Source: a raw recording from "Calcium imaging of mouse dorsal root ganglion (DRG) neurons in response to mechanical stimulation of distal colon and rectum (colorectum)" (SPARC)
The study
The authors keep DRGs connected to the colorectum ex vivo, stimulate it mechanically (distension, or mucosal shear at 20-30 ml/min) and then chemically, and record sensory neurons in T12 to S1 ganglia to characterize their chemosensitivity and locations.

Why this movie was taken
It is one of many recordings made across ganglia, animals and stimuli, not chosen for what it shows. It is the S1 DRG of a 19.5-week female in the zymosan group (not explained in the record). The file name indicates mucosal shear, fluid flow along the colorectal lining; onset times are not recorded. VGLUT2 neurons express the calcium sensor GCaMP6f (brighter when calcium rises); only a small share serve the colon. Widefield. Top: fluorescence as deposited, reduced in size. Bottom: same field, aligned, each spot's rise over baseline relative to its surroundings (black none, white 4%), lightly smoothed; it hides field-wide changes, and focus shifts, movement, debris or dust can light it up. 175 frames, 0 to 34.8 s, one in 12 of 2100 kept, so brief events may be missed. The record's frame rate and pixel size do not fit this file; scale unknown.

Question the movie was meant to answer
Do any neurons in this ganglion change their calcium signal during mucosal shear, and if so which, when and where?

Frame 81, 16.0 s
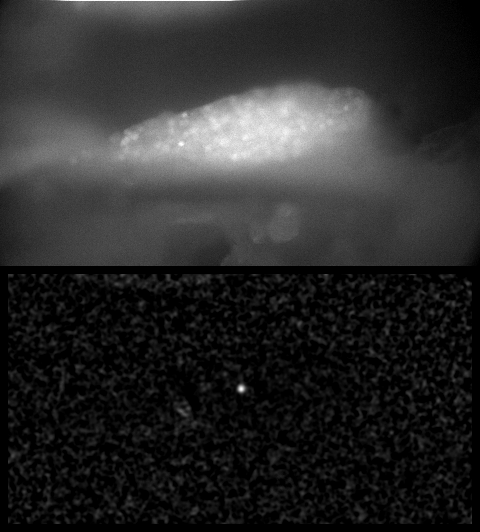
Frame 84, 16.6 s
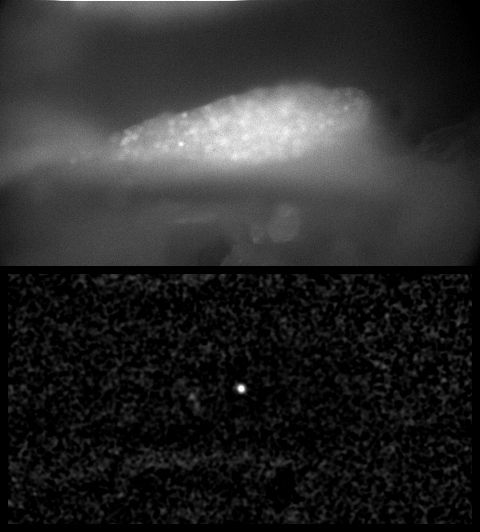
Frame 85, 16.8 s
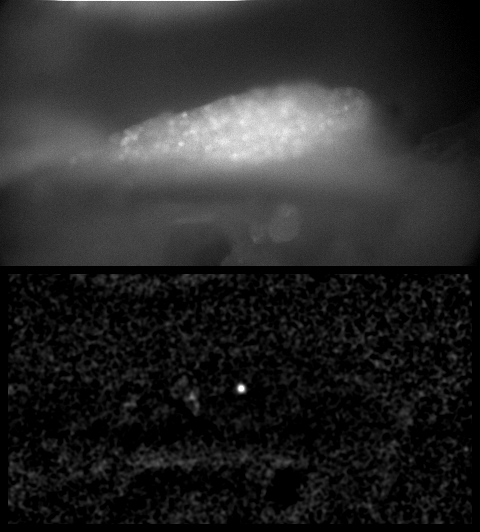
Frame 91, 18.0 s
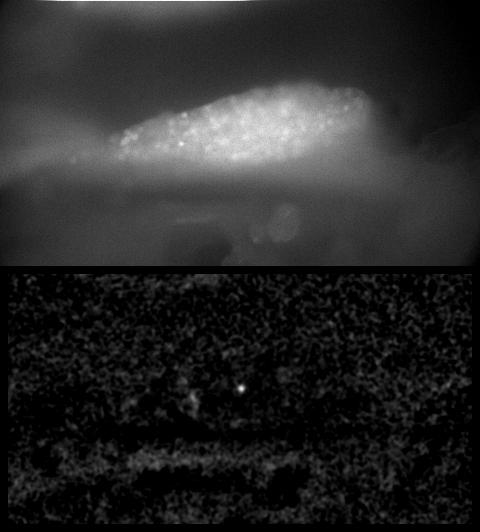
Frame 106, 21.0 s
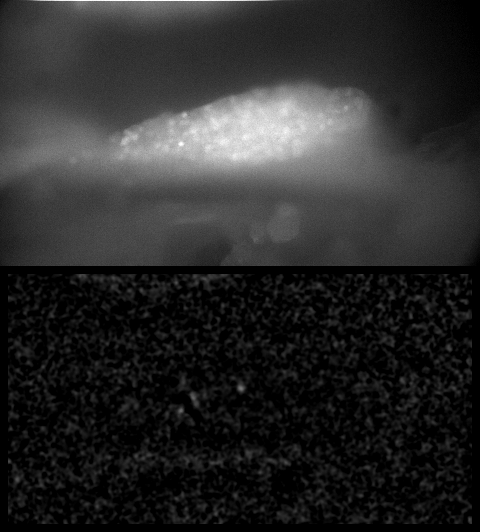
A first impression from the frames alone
A single S1 neuron gives a run of about four calcium rises, then wanes. A compact spot at a fixed place rises from 12.8 s, peaks near 14.0, 17.0 and 19.6 s, then gives a clearly smaller rise at 23.2 s; weak rises follow near 25.0 and 27.2 s. It stands alone, has no dark edge, and both rises and falls while the field's light is steady, so calcium entry is the best reading. The first three peaks are similar and the fourth drops to about half, which looks more like a step down than a smooth decay. A shear-driven ending that adapts, a stimulus that stops near 20 s, and an intrinsic burst run would all fit; onset is unknown.

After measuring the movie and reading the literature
A waning burst in one sensory neuron
One nerve cell in one mouse sacral ganglion fired for about eight seconds and then tailed off during a recording labelled as fluid flow through the colon, but it also fired during one labelled as colon stretching, and no recording without a stimulus exists to show that flow was the cause.

The causal question cannot be answered from these files: there is no logged onset, no no-flow control and no second shear trial at this plane. The one timing test available is uninformative, since a run this long would fall inside the inferred flow window 44% of the time by chance.

What is seen is one active neuron. A soma-sized spot near the ganglion's centre brightens from 12.8 s, peaks at 14.0, 17.0 and 19.6 s at 5-6% over its surroundings, then makes smaller rises at 23.0 s and, weakly, later. Comparison somata stay below 2.2%, the footprint is fixed, and none of 4000 noise surrogates reproduces the three peaks. The traces come from the deposited images, not the smoothed panel; keeping one frame in twelve could merge spikes but not create this.

Two parts of the first description fail. The light dims three times, and the first dip begins with the second rise; the loss is common to all cells and largely cancels locally. And the fourth rise is not half-sized: measured from the trough, rises three and four are 1.6 and 1.7%. The plateau falls, as expected when summating transients become less frequent. Decays of 1.2-1.4 s match the published 1.31 s single-spike width. Sparse deconvolution declines as 11.0, 12.4, 8.3, 2.6, 0.3 per 3 s, although a step plus a few late spikes is not excluded.

For flow: ganglion movement begins near 5.6 s and relaxes near 27 s, in both halves, with similar small steps in the second S1 shear movie but not in T12. On that proxy the neuron starts late and wanes while flow continues. Against flow: the cell is elevated at frame 1 and gives a small event at 33.4 s. In the distension recording at the same plane, the same soma fires from 25.2 to about 34.5 s, above 63 of 63 others, and does not fade steadily there. In T12, 3 of 7 spots are already above half-maximum at frame 1. The two other-plane S1 movies show nothing at this site, probably because of focus.

So the activity is real; its waning was seen once, in one cell; irregular ongoing firing is slightly favoured over a flow response. PMC7991386 already describes shear-evoked single-spike transients. PMC6513768 reports shear-plus-distension cells absent from S1, but this cell does not meet that class definition. What is left as new is one ambiguous time course. Repeated shear with flow-off controls at this plane, read at full rate, would decide.

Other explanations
1. Flow-driven firing, late in onset and waning in maintained flow: ~38%. For: ganglion movement starts near 5.6 s and a 0.14 px relaxation occurs near 27.4 s, the same in both halves of the ganglion and absent at the light-dip edges; Lyr1 shear has steps of about 0.1 px at similar times. Against: starts ~7 s after inferred onset and after the strong jolts (6-11 s); chance overlap 44%; cell also active with distension; the third shear movie, T12, shows no such steps, so the window rests on 2 of 3 shear movies.
2. Flow stopping near 20 s: ~7%. Against: movement relaxes near 27 s. Not excluded, because movement is only a proxy.
3. Secondary drive, e.g. a colon contraction: ~5%. Ganglion quiet to ~0.1 px in the run; colon not filmed.
4. Light, movement, focus or dust: ~3%. Against: trace not shared by other somata, compact footprint, recurrence at the same soma. For: second rise starts with the dip; dust rings lie near the cell in Lyr2_2d and make its small 3-6 s events doubtful.

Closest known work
PMC7991386 (opened in part), nearest: same preparation, sensor, stimuli and event type. Left over: only this one cell's time course in a zymosan female, and its activity in two stimulus files.
PMC6513768 (opened in part): same laboratory, L5-S1; Fig 3C caption shows a typical shear response; transients recover in 1-2 s and summate above 0.5 Hz, which explains the rippled plateau. Reports muscular-mucosal afferents (shear plus all four distension pressures) absent from S1 among 791 afferents (8.3% in S1). This cell fires strongly only late in the distension file, so it does not meet that definition and does not contradict the paper.
PMC3791392 (search result only): stretch-activated firing at mouse colon afferent endings; different site and stimulus.

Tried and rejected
Motion: correlation with y shift -0.03, x shift 0.24, sharpness -0.37, field brightness -0.37; the last two reflect the dip overlapping the run. Noise as source of the three peaks: rejected, 0 of 4000. Timing as evidence for flow: rejected, 44% by chance. Annulus choice: peaks kept. Unpenalised NNLS fitted noise exactly; discarded, replaced by a sparse fit. Lag-1 test at 0.4-5.4 s: second of 64, partly decay from frame 1. Lag-1 test at 5.6-12.2 s: first of 64, a period that includes the jolts. Phase-correlation shifts in Lyr2_2d flip between two values and give no clean step times. Averaging: the bottom panel is smoothed in time and clips, so all numbers for this cell come from the deposited panel; keeping 1 frame in 12 can merge or miss spikes but cannot create a seconds-long focal rise. Searches 21, 22, 27, 29 gave nothing closer.

